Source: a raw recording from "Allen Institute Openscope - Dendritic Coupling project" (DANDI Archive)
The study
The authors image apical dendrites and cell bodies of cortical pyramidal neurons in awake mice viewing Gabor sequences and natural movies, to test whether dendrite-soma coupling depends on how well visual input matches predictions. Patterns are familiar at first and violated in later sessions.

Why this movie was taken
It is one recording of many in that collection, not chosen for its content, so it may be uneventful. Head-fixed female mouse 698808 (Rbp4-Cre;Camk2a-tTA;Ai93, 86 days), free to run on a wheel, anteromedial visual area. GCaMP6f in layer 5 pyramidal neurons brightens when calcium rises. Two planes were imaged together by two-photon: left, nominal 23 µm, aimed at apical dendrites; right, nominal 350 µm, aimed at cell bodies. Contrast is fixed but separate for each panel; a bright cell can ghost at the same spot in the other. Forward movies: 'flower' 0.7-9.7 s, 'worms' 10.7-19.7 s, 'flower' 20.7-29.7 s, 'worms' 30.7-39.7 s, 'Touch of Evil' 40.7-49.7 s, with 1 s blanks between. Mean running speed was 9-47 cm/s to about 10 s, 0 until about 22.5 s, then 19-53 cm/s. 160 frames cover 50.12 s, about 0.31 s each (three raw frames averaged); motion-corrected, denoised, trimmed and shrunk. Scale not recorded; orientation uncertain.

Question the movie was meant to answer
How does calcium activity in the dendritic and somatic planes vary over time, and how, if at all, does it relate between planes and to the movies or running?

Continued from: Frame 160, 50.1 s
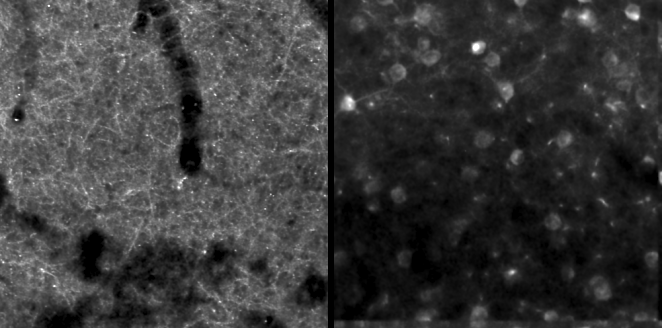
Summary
Layer 5 pyramidal neurons combine input to the cell body with input to an apical tuft near the surface. GCaMP6f shows calcium rising at either level when spikes or dendritic spikes open calcium channels, then falling over a second or so. Here both levels fired in brief, scattered episodes above a resting mesh and mostly steady somata. The brightest soma at 0 s faded to a ring but fired again many times while the mouse ran. A tuft lit branch by branch at 2.5–3.8 s, and several tufts and somata turned over at 11.7–12.9 s. A tapered soma flared with the same shallow segments at 6.0, 24.9, 26.5 and 36.6 s, and another with its own segments at 34.0 and 37.8–38.1 s. Around running onset, 22.4–24.9 s, successive tufts and somata lit, though focal shift may contribute. A wide arbor flashed at 32.2 s, a fork stayed lit at 42.2–43.5 s, and a tuft lit at 48.9 s above a soma already intense at 48.2 s.

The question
The movie answers this partly. Activity in both planes is sparse, brief and asynchronous. Between planes, some cells are probably coupled: two somata repeatedly fired with the same tuft segments, and a dim soma matched one curved segment in three bouts at 15.1–17.0 s. No dendrite was traced, so this is strong correlation rather than proof. Coupling is incomplete: weaker flares of the tapered soma at 7.2 and 33.4 s left its segments dark, somata flared without visible arbors at 19.2 s, and a fork lit at 42.2 s as a soma dimmed. This fits primary visual cortex, where almost all tuft events also appear in the soma but about 40% of somatic events fade on the way to the tuft (PMC6974354). No movie onset drew a consistent response. Somatic calcium peaks were about half as frequent during the 10–22.5 s stop as during running, and several somata active in running were silent then. But only one stop was filmed, the same mouse's activity varied as widely in another recording while it stayed still, and strong events occurred at rest. In this cortical area running often lowers average activity, with cells of both signs (PMC8967903).

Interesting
First, branches of one apparent tuft lit in stages at 2.5–3.2 s and dimmed separately by 3.8 s, whereas the 32.2 s arbor rose and fell together. Tufts may switch between branch-restricted and global events. Confidence is low: restricted events are rare in primary visual cortex (PMC6974354), and focal shift while running or several cells could mimic staging. Sparse labelling with fast volumetric imaging would test it.

Second, one soma flared at 46.3 s without the tuft that lit 0.3–0.6 s after it became intense at 48.2 s, and the tapered soma's weak flares lacked its segments. Tuft invasion may need strong or prolonged firing, or be gated by inhibition. Confidence is moderate for the tapered cell, low for the other, seen once. Tracing the neurons, then imaging both levels while silencing dendrite-targeting interneurons, would test it.

Third, a row of points lit at 3.8, 26.8, 33.7 and 36.6–38.5 s, often near flares of the tapered soma. It may be layer 5 axon in layer 1, perhaps even that cell's own, carrying output to the level where tufts receive input. Confidence is low; spines or thin dendrites are alternatives. Axon-targeted GCaMP or post hoc reconstruction would tell.

